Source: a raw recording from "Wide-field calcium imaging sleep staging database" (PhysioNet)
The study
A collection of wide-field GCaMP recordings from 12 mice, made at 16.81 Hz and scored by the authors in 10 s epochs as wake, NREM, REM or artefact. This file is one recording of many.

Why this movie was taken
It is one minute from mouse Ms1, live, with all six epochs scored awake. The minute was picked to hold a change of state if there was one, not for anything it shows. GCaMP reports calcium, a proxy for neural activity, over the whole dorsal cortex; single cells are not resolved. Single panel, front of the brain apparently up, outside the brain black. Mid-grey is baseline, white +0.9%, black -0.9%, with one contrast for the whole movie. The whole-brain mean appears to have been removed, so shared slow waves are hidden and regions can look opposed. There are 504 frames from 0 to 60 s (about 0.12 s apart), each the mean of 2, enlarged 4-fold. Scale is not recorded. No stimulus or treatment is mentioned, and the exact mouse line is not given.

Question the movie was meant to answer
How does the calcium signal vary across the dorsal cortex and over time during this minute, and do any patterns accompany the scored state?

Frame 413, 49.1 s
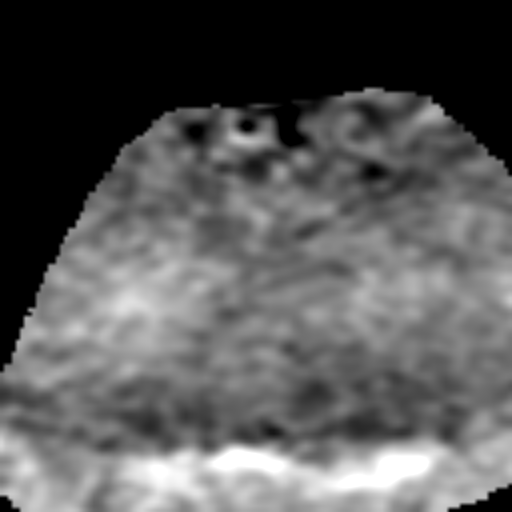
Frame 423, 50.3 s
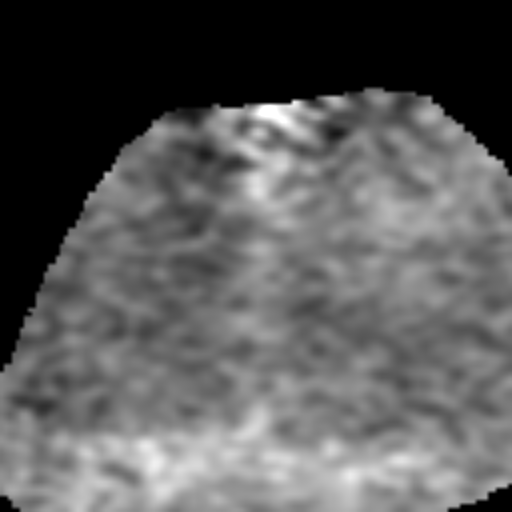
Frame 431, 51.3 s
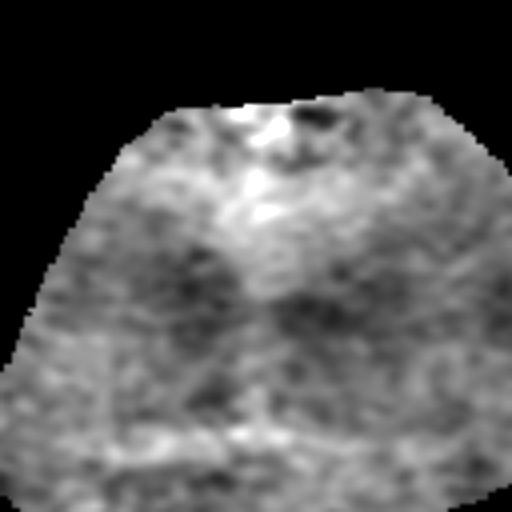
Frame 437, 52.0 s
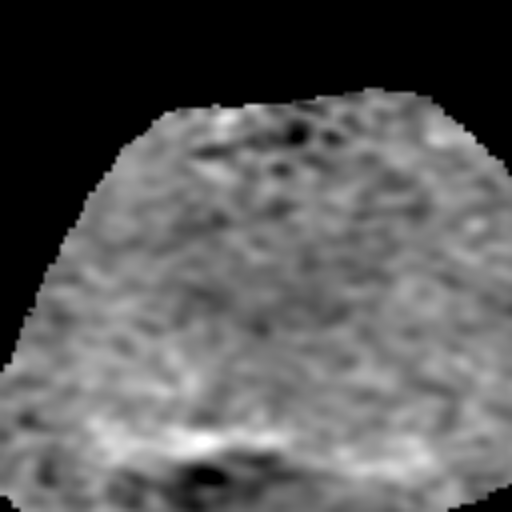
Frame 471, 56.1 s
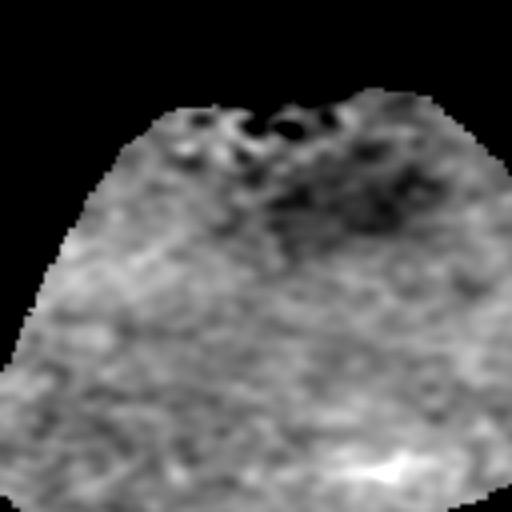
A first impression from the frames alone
Two jolts recruit overlapping but different lateral maps. Seen: lateral cortex rises on both sides with margin disturbances at about 48.8 and 59.3-59.9 s. In the stronger hemisphere the rise at 49.1 s is compact and central, while at 59.9 s it is broader and centred clearly farther forward. By the notes, the second rise starts slightly before the margin jolt and the first starts with it. Inference: a shift in centre fits different body parts driving different parts of the limb or face map, and is harder to explain as one fixed optical artefact. Rivals: the deeper frontal low at 59.9 s changes what mean removal adds, the movie ends before decay, and the lead is only one or two frames in a file with about 252 distinct frames.

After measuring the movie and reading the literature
Two jolts, a shift in position not established
Twice in this minute the side of the brain brightened together with a jolt of the image, but two such events are too few and too noisy to tell whether the second bright patch really lay farther forward than the first.

What cannot be shown comes first. Whether the two jolts used different parts of the lateral map needs many jolts, body video, raw frames and a reference channel; none is available. The position tests I could run failed their positive control: artificial patches moved forward by 4-15 pixels were detected 0-23% of the time. I therefore neither confirm nor refute a shift.

What is seen is simpler. Whole-field jumps occur at 48.7 s and 59.4-59.9 s, and in 2 of 2 the left lateral cortex brightens, the two largest rises of that region in the movie. The other side responds weakly.

The first reader compared 49.1 s, when the first response is fading, with 59.9 s, when the second is still under way. Averaged near their maxima, the peaks lie at (35,74) and (33,74); the centroids differ by 4.4 pixels, within error. Residual and contrast tests are also not significant. In simulations this small a difference is about five times commoner with no shift than with one of 10 pixels, but only twice as common as with 6. Against me, the second patch lies 8 and 4 pixels forward at later lags, the fits put it 6 pixels forward, and it is broader.

The claimed lead is weak: the lateral patch rises before the obvious jolt, but so does change at the rear margin, and quiet stretches match either about 4-6% of the time.

Is the rise neural? Probably, not certainly. After the first event it fades within about a second while the margin stays raised for two, and a strong jolt at f290 gives only a brief blip beforehand. Similar maps occur in the mostly REM movie with little rear-margin motion, but I chose those by the same region, and two have moderate whole-field jolts. Searched without that choice, the place appears in only 1 of 12, 1 of 12 and 0 of 12 top rises, and in 2 of 15 other jolt-chosen events. It is not a general hot spot. Motion clearly marks the front and rear margins in the same frames. Mean removal cannot make a local peak, but it and the cut at f504 limit comparison of shape.

Movement and body part are inferred. Limb displacement activating forelimb S1 and M1 is published (PMC10097678), as are movement-linked maps by body part (PMC7332290). The ordinary account, two movement-related lateral rises of unresolved relative position in one mouse, suffices; nothing new is established.

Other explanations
1. Different body parts drive different submaps (first reader). For: B broader and up to 8 px forward at late lags. Against: averaged peaks agree; no significant difference, but power low. About 20%.
2. Motion or optical artefact makes most of the lateral rise. For: coincidence with jolts, frontal black lobe and midline speckle in the same frames. Against: dissociation in time from the rear margin and near-absence at f290. No reference channel or raw frames, so not excluded. About 12%.
3. Mean removal with the deep frontal low shapes B. A uniform offset cannot move a local peak, but the frontal gradient can bias fits and the half-height outline. About 5% as the main cause of the apparent breadth and shift.
4. Haemodynamic change: A's onset within 1-2 frames (0.12-0.24 s) is fast for it. About 3%.

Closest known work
Nearest opened: PMC10097678 (passages): passive forelimb displacement activates contralateral forelimb S1 and M1 in wide-field calcium imaging; the peak was consistent across mice for touch but not for proprioception. Same: limb movement and lateral sensorimotor activation. Differs: controlled stimulus, atlas registration, no spontaneous jolts.
PMC7332290 (passages): body cameras and mesoscale GCaMP; tongue, whisker and hindlimb correlation maps. Same: movement-linked maps by body part. Differs: movement measured, no event-by-event shift.
PMC10120783 (passages): activation at locomotion onset, S1 largest in steady walking. Differs: treadmill.
PMC5648115 (passages): awake GCaMP functional connectivity with hindpaw stimulation. Differs: no single movements.
PMC13326863 (abstract opening only): whisking with subtle whole-body twitches; auditory cortex.
Left as new: nothing established; a jolt-to-jolt shift would be new only if shown.

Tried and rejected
My first draft's claim that both events share one position and that the spot recurs in REM: withdrawn, because the position tests have almost no power and the recurrence was selected by the same ROI; an unselected search gives 1/12, 1/12 and 0/12. Noise null for map correlation too wide (r 0.79, 97.5% = 0.80). Gaussian fits: B's width hits the 30 px bound and trades off with the frontal gradient, but they favour a shift of about 6 px. Image displacement: needs raw frames. Other mice: unregistered. Duplicate frames: none adjacent.
Could processing produce it? Mean removal and pair-averaging cannot create a local lateral peak but can blur onset order by a frame; mean removal and the end of the excerpt at f504 limit any comparison of shape and phase. Display clipping is heavy at f504 (948 native px at either limit), mainly at front and rear margins by eye.

